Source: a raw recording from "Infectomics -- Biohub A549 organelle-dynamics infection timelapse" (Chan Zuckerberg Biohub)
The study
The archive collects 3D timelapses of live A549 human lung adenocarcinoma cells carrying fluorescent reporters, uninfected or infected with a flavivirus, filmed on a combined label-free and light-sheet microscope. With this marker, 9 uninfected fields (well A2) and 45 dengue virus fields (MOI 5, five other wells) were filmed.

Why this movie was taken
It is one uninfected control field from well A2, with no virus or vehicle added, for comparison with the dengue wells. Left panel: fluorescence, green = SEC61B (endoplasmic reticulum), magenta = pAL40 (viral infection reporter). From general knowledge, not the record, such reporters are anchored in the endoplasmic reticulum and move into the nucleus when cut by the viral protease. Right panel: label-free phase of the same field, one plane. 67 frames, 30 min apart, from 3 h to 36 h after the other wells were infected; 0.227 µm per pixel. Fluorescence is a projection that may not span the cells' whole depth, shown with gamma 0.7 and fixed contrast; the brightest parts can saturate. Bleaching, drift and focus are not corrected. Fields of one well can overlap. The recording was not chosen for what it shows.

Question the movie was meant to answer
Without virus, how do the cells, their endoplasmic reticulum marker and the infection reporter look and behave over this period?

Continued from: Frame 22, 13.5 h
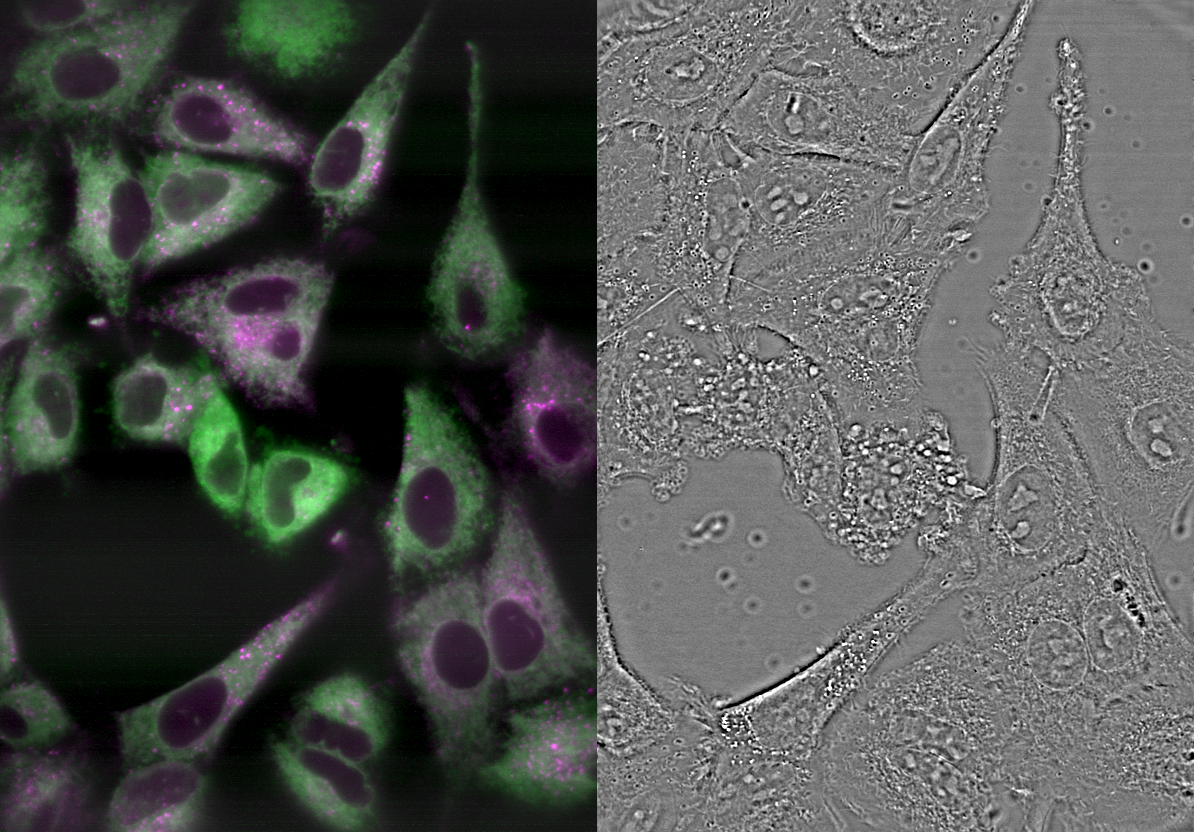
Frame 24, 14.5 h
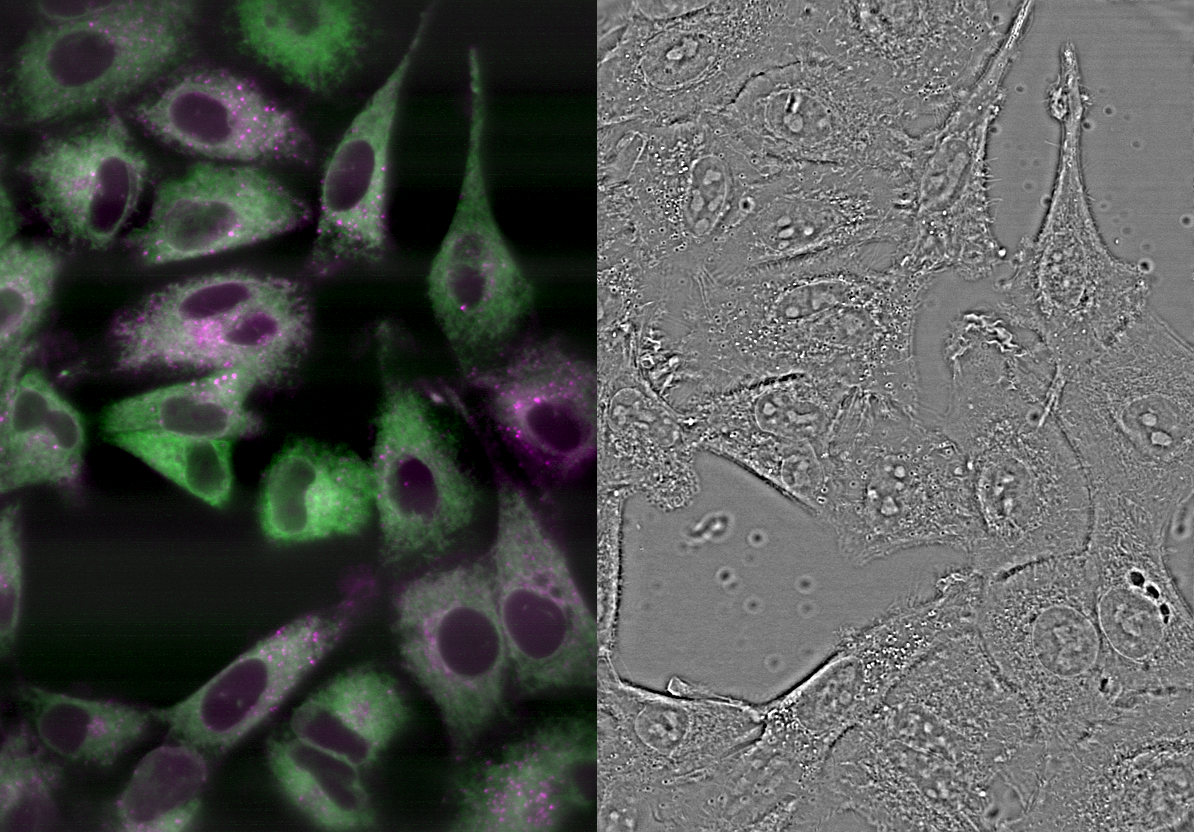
Spreading and migration replace division in this interval. The bright daughters lose most of their refractile bodies by 14 h and flatten by 14.5 h, so the blebbing was reversible and did not lead to death. Their SEC61B-rich bodies then part: one lies along the punctate daughter of the lobed cell, while the other keeps its bean-shaped nucleus, with dense ER and pAL40 puncta in the concavity, probably around the centrosome.

Next to them, a cell advances a broad ruffling lamella into the gap below the long-tailed cell. Only a narrow SEC61B projection follows, suggesting that actin protrusion leads and ER enters later. A shorter-lived ruffle on the long-tailed cell is gone by 14.5 h.

In one of the cells with the formerly facing nuclei, dark phase bodies enlarge and match holes in the ER, fitting growing or fusing vacuoles. The presumed binucleate cell lengthens with its pAL40 cluster still between both nuclei, and nuclear pAL40 stays weak throughout.

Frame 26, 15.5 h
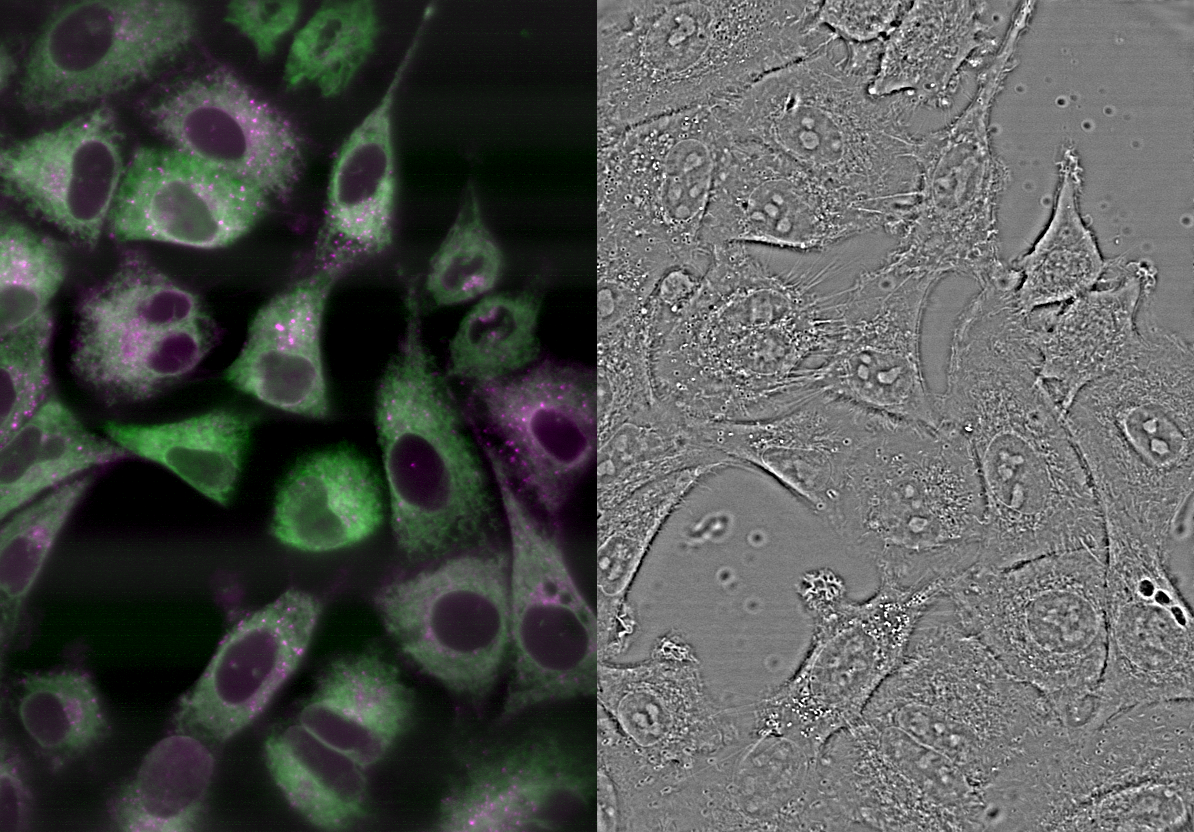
Two more cells divide. The long-tailed cell still has a spread body at 14.5 h, but its nucleus already looks mottled. By 15 h its tail has shortened onto a thin retraction fibre, and SEC61B surrounds separate ER-poor patches, probably chromosome masses. By 15.5 h it is two adjoining daughters, one inheriting the pointed tip, with folded nuclei and pAL40 puncta in their concavities. Like the lobed cell, it never appears as a full sphere. The cell at the upper edge does round by 15 h and is two bodies by 15.5 h, so rounding varies between cells.

The punctate daughter slides off its bright neighbour into the gap. Its pAL40 puncta become fewer and larger beside the nucleus, suggesting clustering or fusion.

The presumed binucleate cell becomes compact, with retraction fibres at its margin. Both nuclei shift to one side, opposite a looser pAL40 cluster, and one ER net still encloses them. The lower ruffling cell also shortens, leaving a beaded protrusion beside the gap. Nuclear pAL40 stays weak.

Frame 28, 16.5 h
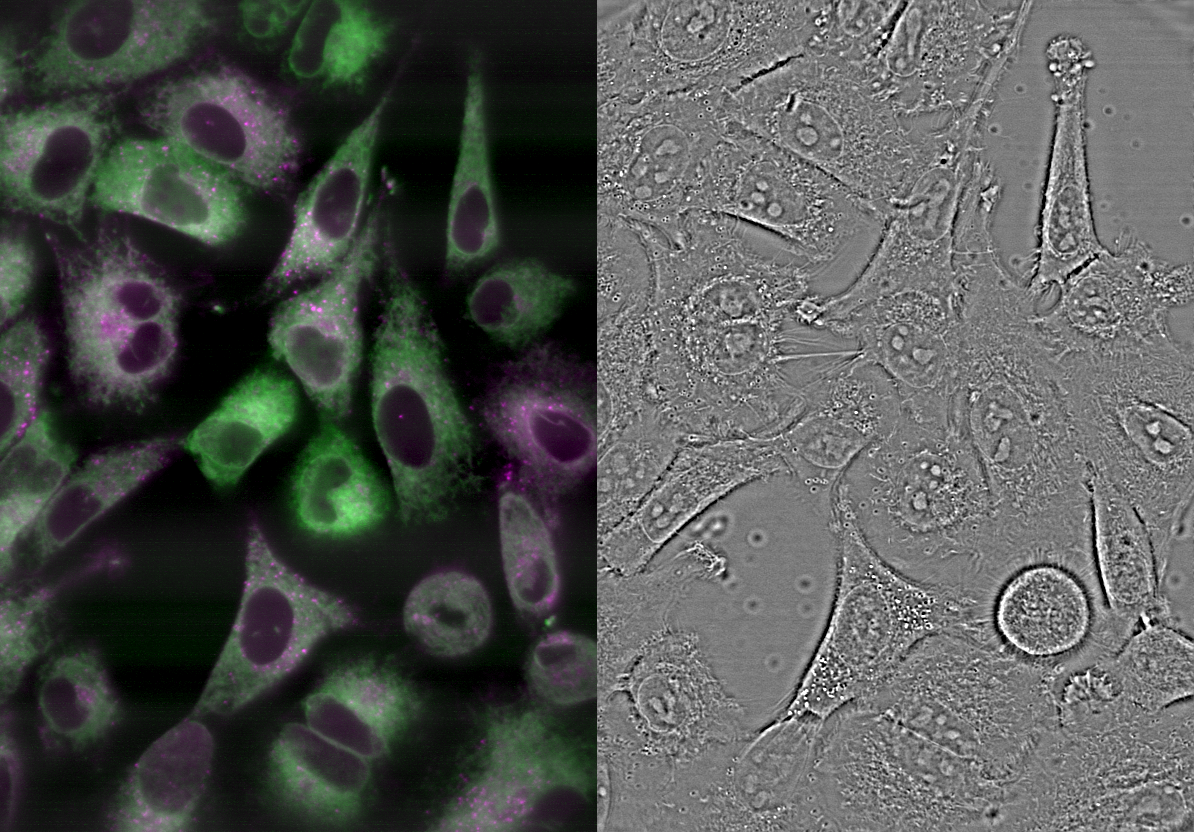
The vacuolated cell at the field edge divides, and its neighbour, apparently the other cell of the formerly facing pair, enters mitosis. By 16 h the first is rounded around an ER-poor centre but keeps a long, thin tail. By 16.5 h it is two daughters, one elongated along the tail's former path, so retained adhesions may guide respreading. The neighbour is flat at 16 h and a sphere at 16.5 h, its SEC61B surrounding a narrow ER-free bar, probably a metaphase plate seen edge-on. Near-synchrony fits sisters, but A549 cycles usually approach a day, so "recently divided" at 3 h now looks less likely.

The long-tailed cell's tip-inheriting daughter polarizes, stretching into free space behind a blebbing or ruffling tip. A bright daughter's nucleus bends into a C around dense ER, presumably under cytoskeletal or centrosomal load. The presumed binucleate cell keeps its juxtanuclear pAL40 cluster, and nuclear pAL40 shows no sustained rise.

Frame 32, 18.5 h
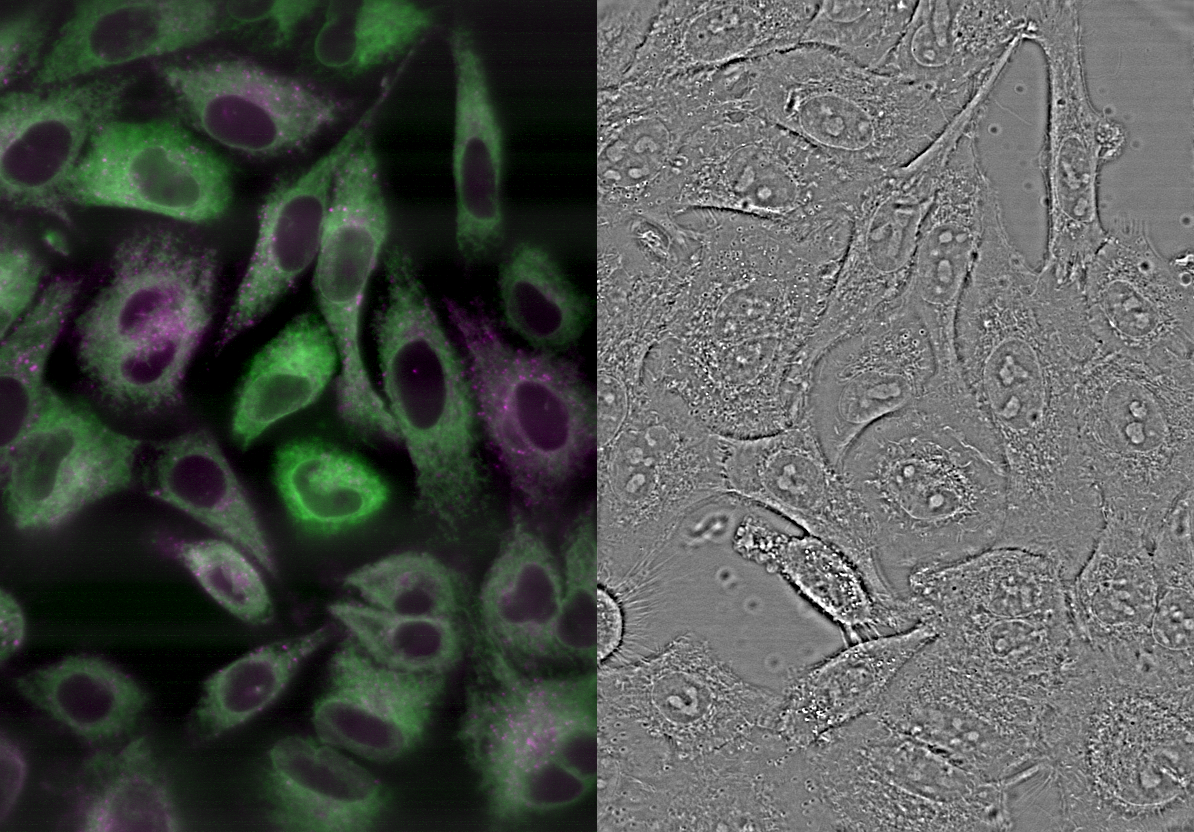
Two more divisions proceed here, both without virus. The sphere splits by 17 h, supporting the metaphase reading, and its daughters are abutting with rebuilt SEC61B envelopes by 17.5 h. The triangular cell is flat at 16.5 h, teardrop-shaped around an ER-poor centre with a pAL40-containing tail at 17 h, and two spheres at 17.5 h. Its daughters then elongate beside the gap by 18.5 h, still compact and refractile. A third cell, spread at 18 h, is a sphere with many retraction fibres at the field edge by 18.5 h, probably entering mitosis.

In the presumed binucleate cell, the pAL40 cluster passes between the parting nuclei to their other side, within one ER net. This fits a shared, mobile organizing centre, or rotation of the nuclei around it. The bright cell's C-shaped nucleus persists, while the punctate daughter elongates between neighbours along with its nucleus. The large cell beside that daughter, one of the original spindle-shaped pair, keeps a single pAL40 dot over its nucleus, but diffuse nuclear signal stays weak.

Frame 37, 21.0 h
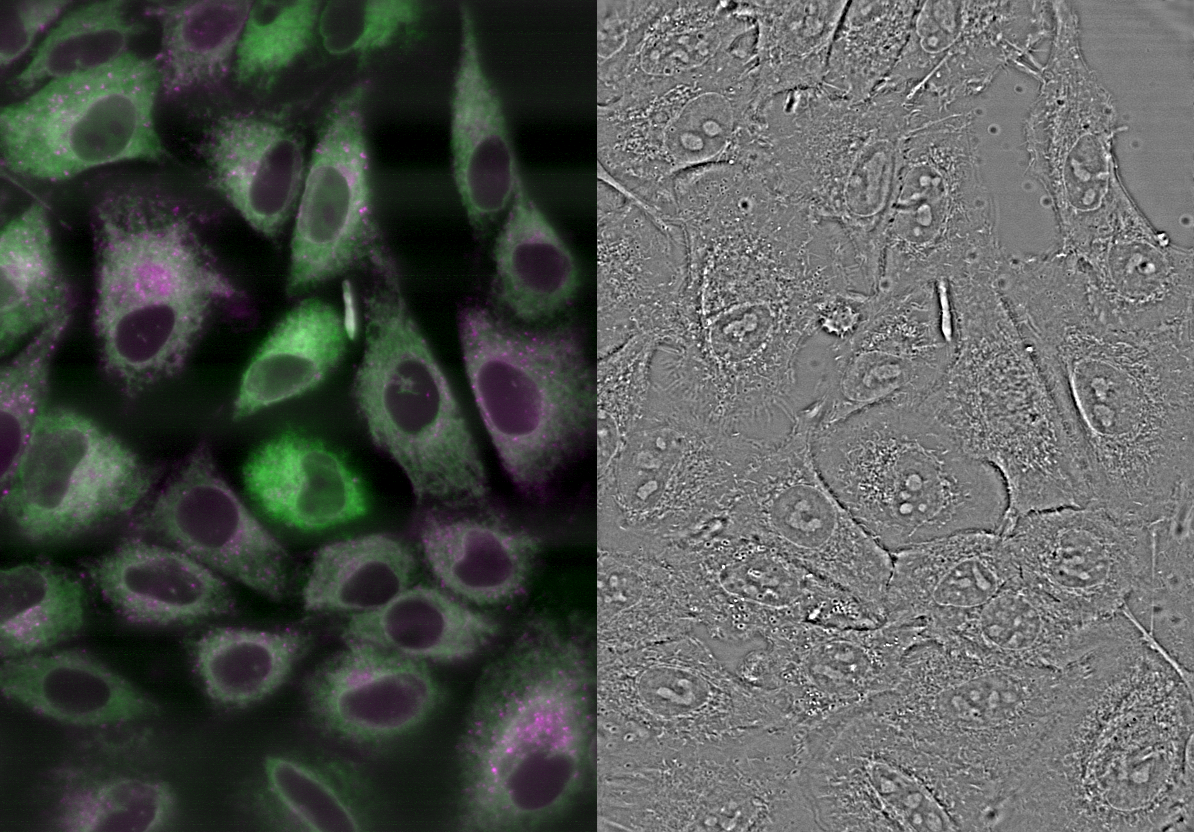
Migration now tears a cell apart at its rear without killing it. The elongated cell wedged between its neighbours, probably the punctate daughter, draws its body away from its adherent tail. The tail thins behind a terminal swelling by 20 h, and by 20.5 h it is a free, rod-shaped fragment retaining SEC61B signal. Strong rear adhesion under actomyosin tension could cause this; the nucleated body stays smooth and compact.

The triangular cell's daughters flatten by 21 h, largely filling the gap. The bright cell's C-shaped nucleus opens to an indented oval by 19 h, so its bending was reversible. At the upper edge a cell shows no clear nuclear rim at 19.5 h, is compact at 20 h with a second small body against it at the field edge, and is flat around one rimmed nucleus by 21 h. It probably divided, with its sister out of view.

The presumed binucleate cell shows only one clear nucleus by 21 h, with the pAL40 cluster where the other lay. Overlap is likely, but a single lobed nucleus becomes possible. Nearby, SEC61B branches across a nucleus, probably envelope folds or overlying ER. Nuclear pAL40 stays weak.

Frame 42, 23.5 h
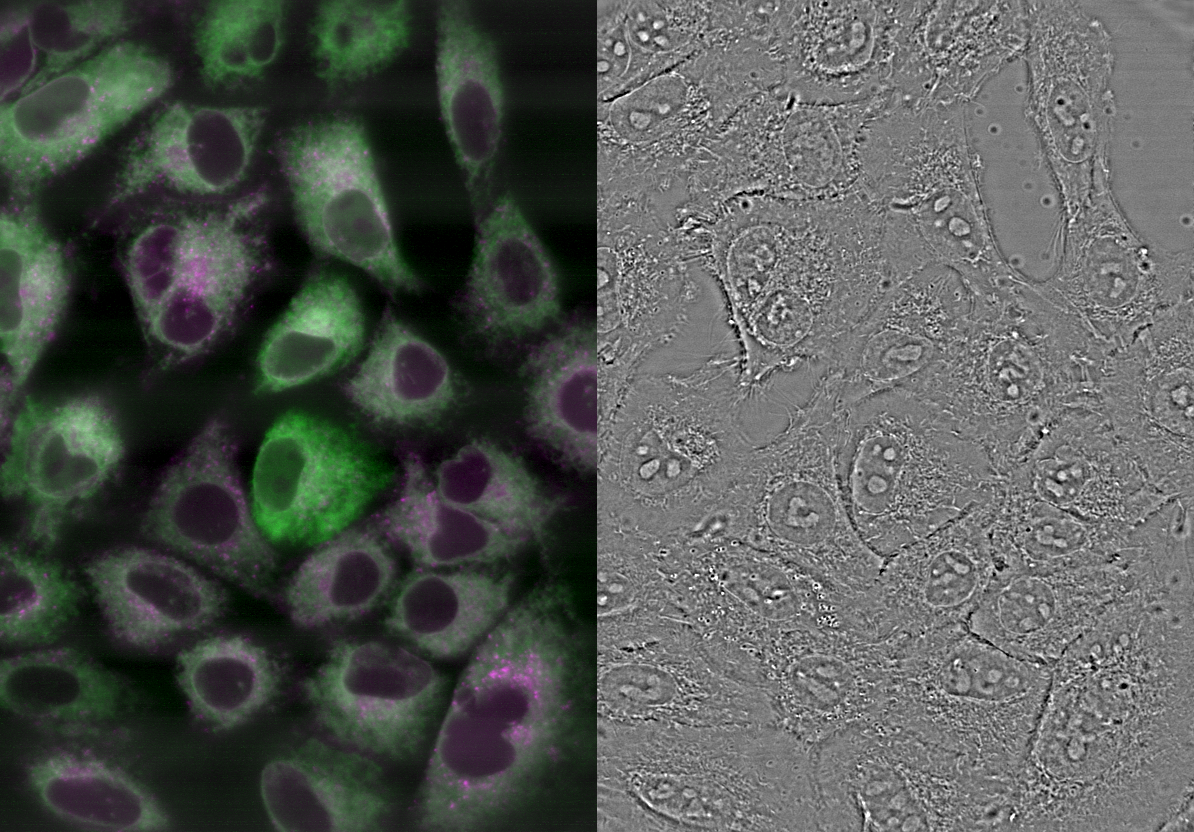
One more cell divides quickly, and it is the one whose nucleus was crossed by branched SEC61B at 21 h. By 21.5 h it is a figure-eight with a deep cleavage furrow, so those branches were probably envelope folding late in prophase, just before breakdown. Its ER is already in both halves. By 22 h each daughter has a SEC61B-rimmed nucleus, and both then flatten, the upper one with an indented nucleus.

The presumed binucleate cell again shows two rimmed nuclei from 21.5 h onward, side by side within one ER net, so overlap, not a single lobed nucleus, explains the 21 h view. The pAL40 cluster sits in the notch between them, as a shared organizing centre would predict.

The detached tail fragment disappears within 30 min, whether by engulfment or washing away. The brightest cell's nucleus goes from C-shaped at 22.5 h to a smooth oval by 23.5 h, another reversible deformation. A large cell moving into view has a bilobed nucleus with pAL40 puncta at its indentation, perhaps a polyploid cell. Nuclear pAL40 stays weak.

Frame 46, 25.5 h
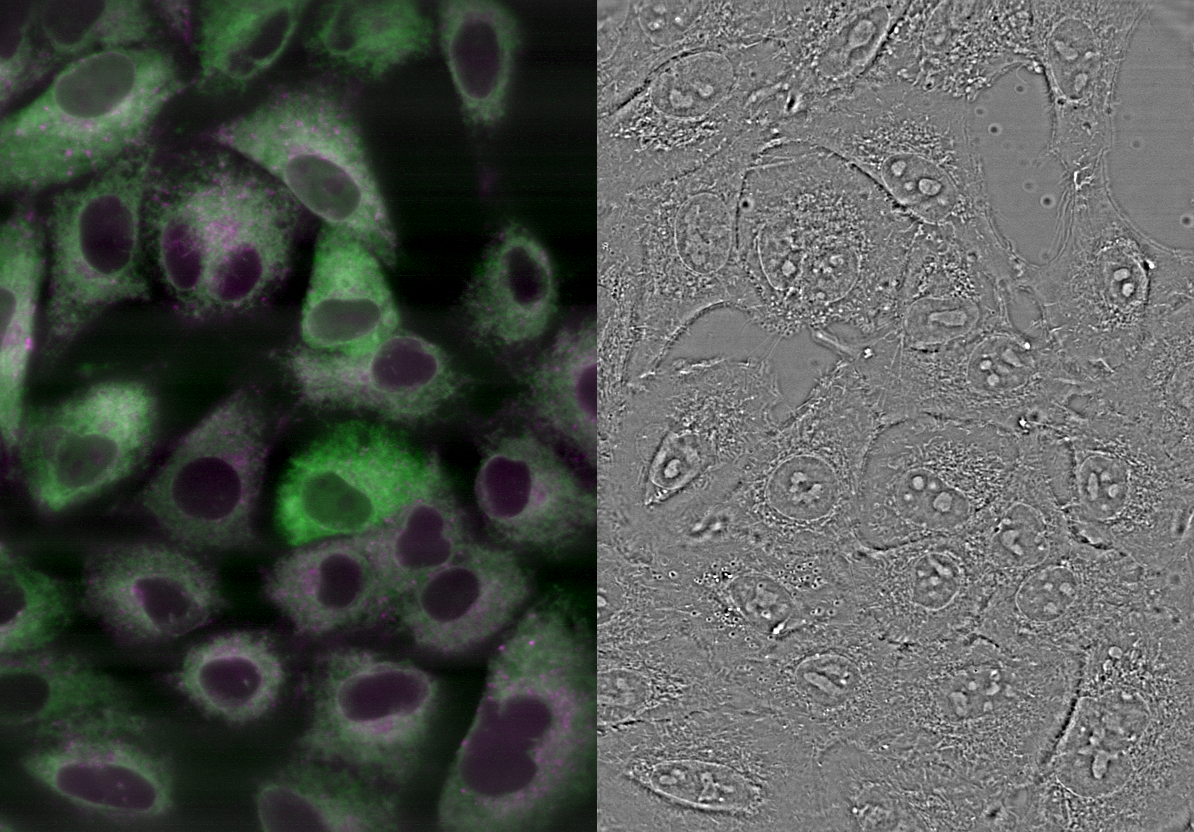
Migration and rearrangement replace division, with no new mitosis evident over these two hours. A neighbour crawls around the presumed binucleate cell from its upper side to its flank, its nucleus turning as it goes. The binucleate cell ruffles strongly along the gap at 24.5–25 h, then withdraws its pointed corner and rounds its outline by 25.5 h. Its two nuclei rotate within one ER net while the pAL40 cluster stays beside their notch, again as a shared organizing centre would predict, though the cluster loosens at the end.

The sisters from the 21.5 h cleavage part, the lower one sliding against the brightest cell, whose own nucleus swings round by 25.5 h. The deeply folded nucleus of the cell beside the gap opens into an oval as that cell elongates.

The large bilobed cell loses most of its bright puncta, through dispersal or movement out of the imaged depth. Nuclear pAL40 stays weak, so these movements do not release it.

